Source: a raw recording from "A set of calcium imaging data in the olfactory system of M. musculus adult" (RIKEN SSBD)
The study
In vivo two-photon GCaMP imaging of the adult mouse olfactory system (sensory neuron cell bodies, their axon terminals in glomeruli, mitral/tufted cells), comparing activity during nasal airflow and during odors at several dilutions.

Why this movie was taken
It is one of many narrow-strip recordings, scanned at about 28 Hz to follow single sniff cycles. The mouse is tracheotomized, with artificial sniffing (one cycle per 0.6 s, inferred). GCaMP3 reports calcium in mitral/tufted cells (dendrites in glomeruli, inferred). Odor: valeraldehyde 1:100 (inferred from the file label), for 12 s; onset near 55 s is inferred, not recorded. Both panels show the same 286 x 24 µm strip, 0.66 µm per displayed pixel. Top: fluorescence, lightly smoothed. Bottom: dF/F against the mean of 48-53 s, 4 µm blur; black no change, red +30%, yellow +80%, white +150% or more, blue -25%, cyan -50%. Each of 292 frames averages 3 scans, 0.096 s apart, covering 48.0-75.9 s of an 81 s recording. No motion or bleaching correction; detector offset not subtracted. No breathing trace.

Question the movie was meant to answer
Does calcium signal in this strip change around odor exposure and with the sniff cycle, and if so where, when and in which direction?

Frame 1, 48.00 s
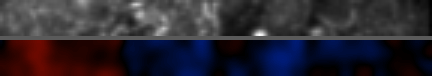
The strip probably crosses several neighbouring glomeruli of the olfactory bulb, where axons of sensory neurons expressing the same odorant receptor converge on the apical dendritic tufts of mitral and tufted cells. Sensory axons release glutamate onto these tufts, and depolarization lets in calcium, which GCaMP3 reports. Periglomerular and short-axon cells, along with granule cells deeper in the bulb, add inhibition, so a glomerulus can be driven or suppressed. Airflow alone can also drive input, because many olfactory sensory neurons are mechanosensitive. Artificial sniffing makes that drive periodic, and valeraldehyde will test how odor changes it.

No odor should be present yet. The fluorescence shows textured, dendrite-like neuropil divided by dimmer gaps, plus a compact bright profile that may be a cell body or a thick dendrite cut across. Calcium is not uniform: a stretch of about 80 µm at the brightly textured end sits modestly above its own baseline mean, while the adjoining neuropil and a rounded, dimmer territory beyond the gap sit slightly below theirs. The sharp change between the first two stretches suggests separate glomerular units, perhaps caught at different phases of the sniff cycle. One frame cannot separate such rhythm from spontaneous activity, noise or slight tissue movement.

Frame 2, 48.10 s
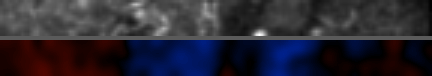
The glomerular neuropil stays in its pre-odor state, with the same spatial division as before. The roughly 80 µm stretch that sat above its baseline mean has slipped part of the way back, while the adjoining neuropil and the rounded territory beyond the gap remain slightly below theirs. A partial fall within 0.1 s is compatible with mitral/tufted dendrites clearing calcium after an earlier input, which could be the last artificial sniff, but a step of about 2% could equally be noise or slight tissue movement.

The step between the raised and lowered stretches holds its place across both frames, which modestly favors two separately driven units over random flicker. The far-end neuropil rises by about 3%, from just below its mean to its mean. That is too little to tell noise from the start of an airflow-driven rise. A sniff rhythm would have to show as a pattern recurring about every 0.6 s, or roughly every six frames.

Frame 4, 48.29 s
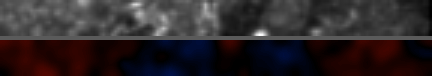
Mitral/tufted dendrites in the previously low territories are probably regaining calcium, still before odor. The rounded territory beyond the gap climbs from about 10% below its baseline mean to about 3% below it over 0.2 s, and the adjoining neuropil recovers alongside it. The far-end neuropil keeps rising, now as one coherent patch of about 55 µm roughly 4% above its mean.

A gradual climb shared by several units fits a new airflow-driven volley from sensory axons, or release from inhibition after the last sniff. Slow axial movement of the tissue could also lift them together, and the steady texture rules out only large lateral shifts. The stretch that began raised dips further and then regains a little, no more than flicker, so it gives little support to the calcium clearance I suggested. A sniff-locked response should turn down again and repeat about 0.6 s later.

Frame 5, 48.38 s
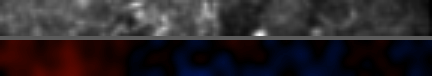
The bulb is still in its pre-odor state, and the glomerular units no longer move together. The far-end neuropil, about 4% above its baseline mean 0.1 s ago, drops back to baseline. This may be the downstroke of a brief airflow-driven rise in its mitral/tufted dendrites. It may also be noise in this dim tissue or a slight shift in depth. The fall is fast for GCaMP3, but a change of only a few percent cannot decide between them.

The rounded territory and adjoining neuropil come within 1-2% of their means and break into patches, so their climb has nearly ended. A shared volley arriving at slightly different times remains possible. The roughly 80 µm stretch that began raised holds about 6% up. Its persistence since the start is a hint of a distinct unit, not evidence of sniff timing.

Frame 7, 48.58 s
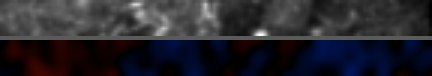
Mitral/tufted dendrites in the far-end neuropil enter a low-calcium phase, still before odor, and complete what may be one airflow cycle. They began about 3% below their baseline mean at 48.00 s, rose to about 4% above it at 48.29 s and are now 4-5% below it for two frames. The two lows lie roughly one 0.6 s sniff period apart. Reduced sensory drive between artificial sniffs, or periglomerular inhibition, could produce the low phase, although a slight shift in depth or noise in this dim tissue could still mimic a single cycle this small.

The rounded territory does not follow and sits near baseline, so the dip is not shared by the whole strip. The stretch that began raised weakens to about 2-3% above baseline. The step between it and the adjoining neuropil is therefore shrinking, and neither of these shows a cycle. The far end is the only candidate for a sniff-locked unit so far.

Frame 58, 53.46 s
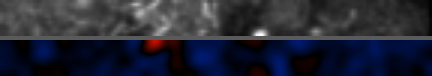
Still before the inferred odor onset, mitral/tufted dendrites in the far-end neuropil follow a weak but regular airflow rhythm. Their calcium makes eight small peaks, at most about 7% above baseline and 0.60 s apart on average, as expected if each artificial sniff drives a small volley. The adjoining neuropil carries a similar ripple, arriving slightly later, while the gap and the first stretch hardly take part. Mechanosensitive sensory axons are the likely source; in other rodent work, airflow drove the axons of about half of all glomeruli [PMC13116878]. The tracheotomized mouse breathes independently of this nasal airflow, so its own breathing should not impose a 0.6 s rhythm, although airflow could still nudge the tissue.

Slower changes ride on top. The adjoining neuropil climbs from about 52.3 s to roughly 10% above baseline at 53.1 s, and the rounded territory reaches about 14% at 52.8 s and again at 53.2 s. Both end slightly below baseline by 53.5 s. They outlast one sniff and may reflect spontaneous input or a slight shift in depth.

One spot about 12 µm across, at the edge of the adjoining neuropil, brightens from about 52.5 s to 20-30%. A thin, slanted process becomes visible there, so either a dendrite has raised its calcium or drift has brought it into view. The first stretch has lost its elevation, so its earlier persistence was weak evidence for a distinct unit.

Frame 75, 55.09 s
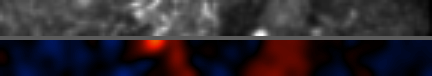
Two neighbouring glomerular units now fluctuate weakly and out of step, just before odor is expected. Mitral/tufted dendrites in the rounded territory rise to about 6% above baseline around 54.6-54.7 s, ease to 2-4%, and reach about 11% at 55.1 s, roughly 0.4-0.5 s later. The adjoining neuropil is weakest near 54.6 s, builds to about 9% over 0.3 s, then falls to about 5% at 55.1 s. Different latencies of airflow-driven input, or periglomerular inhibition, could offset them. A uniform brightness change could not. Depth movement can still affect each unit differently. The far-end neuropil stays within about 6% of baseline, so its small airflow ripple is less evident here.

The spot on the slanted process stays raised, at about 30% on average and 40% at its brightest. It was already higher by 54.5 s, before the inferred odor onset, and barely cycles, so slow drift or sustained dendritic calcium is likelier than odor. No clear valeraldehyde response is visible yet.

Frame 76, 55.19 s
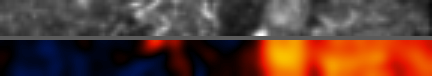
Mitral/tufted dendrites in two neighbouring units have just been strongly driven, in what is probably the first valeraldehyde response. Within about 0.1 s, GCaMP3 rises in the rounded territory from roughly 11% to 60-70% above baseline, and in the far-end neuropil, about 80 µm long, from near baseline to roughly 35-55%. Such an abrupt, near-synchronous rise fits one odor-laden sniff delivering a volley from sensory axons, whose glutamate depolarizes the tufts and admits calcium.

The gap and the neuropil on its other side stay near or slightly below baseline, apart from the already raised slanted process, so the input is selective, as expected if only some glomeruli receive receptors tuned to this odor. Focus change alone would hardly brighten these two regions so strongly while the fluorescence layout holds. A narrow, weaker band between them suggests separate glomeruli, though a shared one is possible. The far end had shown only small ripples until now and is clearly odor-responsive. Whether the response lasts or follows each sniff is still unknown.

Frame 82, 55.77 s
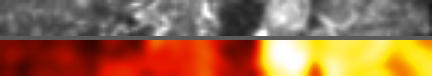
Valeraldehyde now drives mitral/tufted dendrites across most of the strip, in sequence. The rounded territory and far-end neuropil reach their first peak about 0.3 s after they began, near 140-150% and 120% above baseline. The adjoining neuropil and first stretch follow together, about 0.16 s later at half-rise. They reach roughly 47% and 20% at 55.57 s, then sag to about 32% and 16% by 55.77 s.

This corrects my earlier view that input was confined to two regions: selectivity here is one of strength and latency. Sensory axons whose receptors bind the odor less well probably fire later and more weakly, and 1:100 is strong enough to recruit them. Stray light from the bright units cannot explain it all, because the gap responds less than the neuropil beyond it.

The far-end neuropil does not simply hold its peak. It falls to about 90% at 55.67 s and has already turned up to 100% by 55.77 s, so a second volley may be starting. The rounded territory stays high, near the top of the measurable range, as slow GCaMP3 decay or sustained input would allow.

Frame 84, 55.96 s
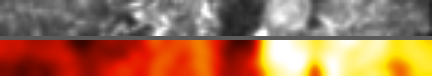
A second odor-laden sniff is now reaching the glomeruli, before the strongly driven dendrites have cleared the first. Mitral/tufted dendrites in the far-end neuropil climb from about 100% to 120% above baseline by 55.86 s and hold there, continuing an upturn that began just after 55.67 s. The rounded territory stays near the top of the display scale, where small changes are hard to see. The adjoining neuropil and first stretch are still sagging at 55.86 s and rebound only by 55.96 s, to about 40% and 20%.

This repeats the earlier order, with the strong units turning up first and the weaker ones about 0.2 s later. The second upturn begins close to 0.6 s after the first rise, which supports sniff-locked sensory drive with unit-specific latency. The gap barely changes, so a general brightness change is unlikely. Slow GCaMP3 decay or sustained input probably makes the strong units summate. One repeat does not prove a rhythm.

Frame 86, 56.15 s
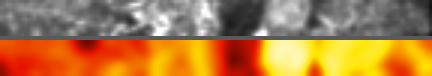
The second odor-laden volley has now reached the weaker glomerular units, while the strongly driven ones are already declining. Over 0.2 s, mitral/tufted dendrites in the adjoining neuropil climb from about 40% to 60% above baseline, with patches above 70%, and those in the first stretch from roughly 20% to 40%. The first stretch's rise is steady and broad.

Meanwhile the rounded territory falls from the top of the scale to about 115%, and the far-end neuropil from about 120% to 90%. Opposite changes across one strip argue against a uniform brightness shift, though depth movement could still contribute locally, and they fit later sensory input to the weaker units. The first stretch now exceeds its first-volley peak, which suggests summation of residual calcium or stronger drive as odor builds up. In the strong units, by contrast, calcium clearance, perhaps with periglomerular inhibition or receptor adaptation, now outweighs input.

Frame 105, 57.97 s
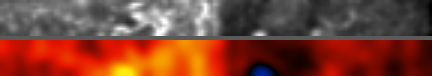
Valeraldehyde should still be present, but the glomeruli it first drove hardest have lost most of their response. Calcium in the rounded territory's mitral/tufted dendrites falls from about 115% to 5% above baseline, and in the far-end neuropil from about 90% to 20%. The adjoining neuropil still reaches about 50% and the first stretch about 28% at 57.97 s, so the ranking has reversed. Bleaching or a uniform dimming would not spare those two. Receptor adaptation, depolarization block of strongly driven sensory axons, or inhibition of their terminals by periglomerular cells could each explain it. In other mice, many glomeruli also changed from steady inhalation-linked glutamate input at low concentration to strongly adapting input at higher concentration [PMC8059884].

The decline is stepped by sniffs. The far-end neuropil peaks at about 86%, 58% and 43%, near 56.5, 57.1 and 57.7 s, so each volley is weaker than the last. The adjoining neuropil and first stretch pulse together at the same 0.6 s interval, about 0.2 s behind, with much smaller losses.

The part of the compact profile closest to the rounded territory dips below baseline, which could be suppression or a small tissue shift. The spot on the slanted process now pulses with its surroundings, so that dendrite is odor-driven as well.

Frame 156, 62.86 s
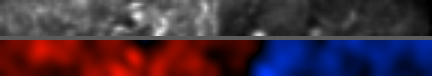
Mitral/tufted dendrites in the units first driven hardest move from a fading response to suppression, although valeraldehyde should still be present. The rounded territory crosses its pre-odor mean near 58.2 s and settles about 15% below it. The far-end neuropil still pulses with each sniff at first, at about 29%, 19% and 14% near 58.3, 58.9 and 59.5 s, reaches baseline near 60 s, and now sits about 10% below it with almost no pulse left. That baseline included some airflow-driven input, so a block or deep adaptation of sensory axons could remove it; periglomerular inhibition could do the same. Strip-wide bleaching would not spare the other units. The rounded territory keeps its fine texture, so any shift in depth must be small.

The weaker units remain tightly coupled to the artificial sniffs. The adjoining neuropil and first stretch pulse together about every 0.6 s through the whole interval. The adjoining neuropil's peaks shrink from about 48% to 21%, while the first stretch holds its peaks at roughly 22-32%, so the two units adapt at different rates. The compact profile is lowered along with the rounded territory.

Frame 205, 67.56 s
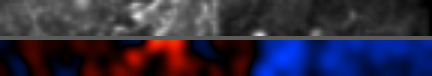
The weaker glomerular units follow nearly every sniff until close to the inferred end of the odor, near 67 s, and then begin to lose their drive. From 63 to 67 s, mitral/tufted dendrites in the adjoining neuropil and first stretch pulse together about every 0.6 s, with peaks near 14-18% and 17-25% above baseline. The last full pulse peaks near 66.9-67.0 s. At the next beat, near 67.6 s, the adjoining neuropil rebounds only to about 10% and the first stretch stays within 5% of baseline. Loss of odor-driven sensory input is the likeliest cause.

The spot on the slanted process had returned to near baseline by about 63 s and rises again from about 66 s to 15-30%. Dendritic calcium or a slight shift in focus could cause this.

The rounded territory deepens to about 20% below baseline and the far-end neuropil stays 10-12% below, with at most a 1-2% ripple. Suppression has therefore not lifted yet, and slow recovery from adaptation or inhibition is the simplest reading.

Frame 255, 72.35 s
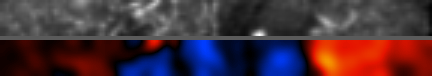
Mitral/tufted dendrites in the far-end neuropil switch from suppression to renewed, sniff-coupled drive within about 1-1.5 s of the inferred odor offset. Their calcium climbs from 12% below baseline to baseline at 67.9 s, then pulses about every 0.6 s, with peaks growing from 19% at 68.5 s to 34%, 45% and about 54% by 71.6 s. Troughs rise to about 20%. Regrowth over several sniffs fits sensory axons recovering gradually from adaptation or depolarization block and responding to airflow, or to lingering odor at a now lower concentration; rebound from inhibition could add to this. A curved process stands out here as it did at the odor peak, so it is probably an active dendrite.

The neighbouring rounded territory stays about 15-20% below baseline. It carries only a ripple of a few percent that follows the far end closely and may be stray light, so the two are probably separate glomeruli.

The adjoining neuropil loses its pulses and falls slightly below baseline by 68.5 s, with patches about 20% down, while its slanted process stays bright. Odor-related suppression around one still-active dendrite, or local movement, could produce this pattern. The first stretch settles at 5-15% above baseline without a clear sniff rhythm.

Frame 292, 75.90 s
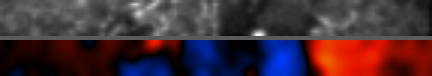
Sniff-coupled drive persists in the far-end neuropil about 9 s after the inferred odor offset, so its recovery was not a single rebound. Mitral/tufted dendrites pulse six times here, about 0.6 s apart, with peaks easing from about 48% above baseline at 72.8 s to 37% at 75.8 s. Within the last cycle calcium falls from about 32% at 75.32 s to 15% at 75.52 s and returns to 37%. Sensory axons probably deliver these volleys in response to airflow or lingering odor. The slow decline favors a fading drive, such as odor washing out, or renewed adaptation. Even the troughs stay above baseline, probably through summation of slow GCaMP3 signals.

The rounded territory stays about 15-20% below baseline with only a few percent of ripple, so its suppression outlasts the odor. Prolonged adaptation or inhibition would do this, as would a lasting shift in depth, though its texture has hardly changed. The lowered patches in the adjoining neuropil also persist. The first stretch drifts down from 5-10% to about baseline and shows no clear pulse, so airflow alone appears to drive it little.

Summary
The strip probably crosses several glomeruli, where odor- and airflow-sensitive sensory axons drive mitral/tufted dendrites while local interneurons limit that drive. From 48 to 55.1 s the far-end and adjoining neuropil carried a weak 0.6 s calcium rhythm, a few percent in size. At 55.19 s the rounded territory and far-end neuropil rose together, reaching about 140-150% and 120% above baseline. The adjoining neuropil and first stretch followed 0.15-0.2 s later and more weakly. Volleys then repeated about every 0.6 s. By 57.97 s the ranking had reversed: the first-driven units had lost most of their calcium, while the adjoining neuropil still peaked near 50%. The rounded territory fell below baseline near 58.2 s and the far end near 60 s, probably through sensory adaptation, depolarization block or inhibition. The weaker units pulsed with the sniffs until about 67-67.6 s. The far-end neuropil recovered from 67.9 s and pulsed on every sniff from about 68.5 s to the end, while the rounded territory stayed about 15-20% low. Three other trials of the same strip repeat this sequence.

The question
Yes, calcium changes with both odor and the sniff cycle. Odor raises it in nearly the whole strip from 55.19 s, most strongly in the rounded territory and far-end neuropil, which then fall below baseline (about 15-20% and 10%). Sniff coupling is clear during odor: pulses recur every 0.60 s, and the adjoining neuropil and first stretch rise in step about 0.2 s after the far end, shortening to about 0.15 s late in the odor. After odor, the far end pulses strongly (19% at 68.5 s to 54% at 71.6 s). Before odor, airflow alone probably drives a rhythm of about 2-3% amplitude in the far-end and adjoining neuropil. The far-end rhythm keeps nearly the same phase as the pulses after odor, in all four trials; the first stretch shows little. Without breathing or odor traces, absolute phase and exact odor timing remain unknown. Airflow-linked movement could mimic the smallest pulses, and the percentages are underestimates because the detector offset is included.

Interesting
1. The units driven first and hardest fell below baseline while weaker units continued. The same suppression appears in all four trials, from a similar starting brightness each time, so bleaching or slow drift is an unlikely cause; movement locked to the odor is harder to exclude. In other mice, suppressed mitral/tufted calcium nearly always accompanied reduced glutamate input [PMC8059884], and habituation to a 30 s odor was mainly peripheral [PMC4585128]. Adaptation or block of sensory axons is therefore my leading guess. Dilution series, imaging of axon terminals, and GABA-B blockade could separate the causes, with a second fluorophore to control for depth.

2. The far-end neuropil resumed pulsing about 1-1.5 s after the inferred odor offset and strengthened over five or six sniffs, unlike its rounded neighbour. Sensory axons may recover and respond to airflow or to residual odor, or the tufts may rebound from inhibition. Some mitral/tufted cells in other mice report a fall in concentration [PMC6397952], but pulses lasting 8 s suggest continued input. The pulses are far larger than before odor, so simple return of airflow drive is not enough; residual odor or sensitization is more likely. Clean-air trials, an odor sensor, and stopping airflow after offset would test this.

3. Weaker units lagged the strong ones by 0.16-0.2 s at onset in every trial, and kept that lag from sniff to sniff. Latency may encode receptor affinity, or inhibition may delay weak units. In other mouse work, the glomeruli activated earliest in a sniff represented odor identity most robustly across concentrations [PMC12236928]. I am confident of the lag to within about 0.05 s, not of its cause. Full-rate scans aligned to a breathing trace, across concentrations, would test it.

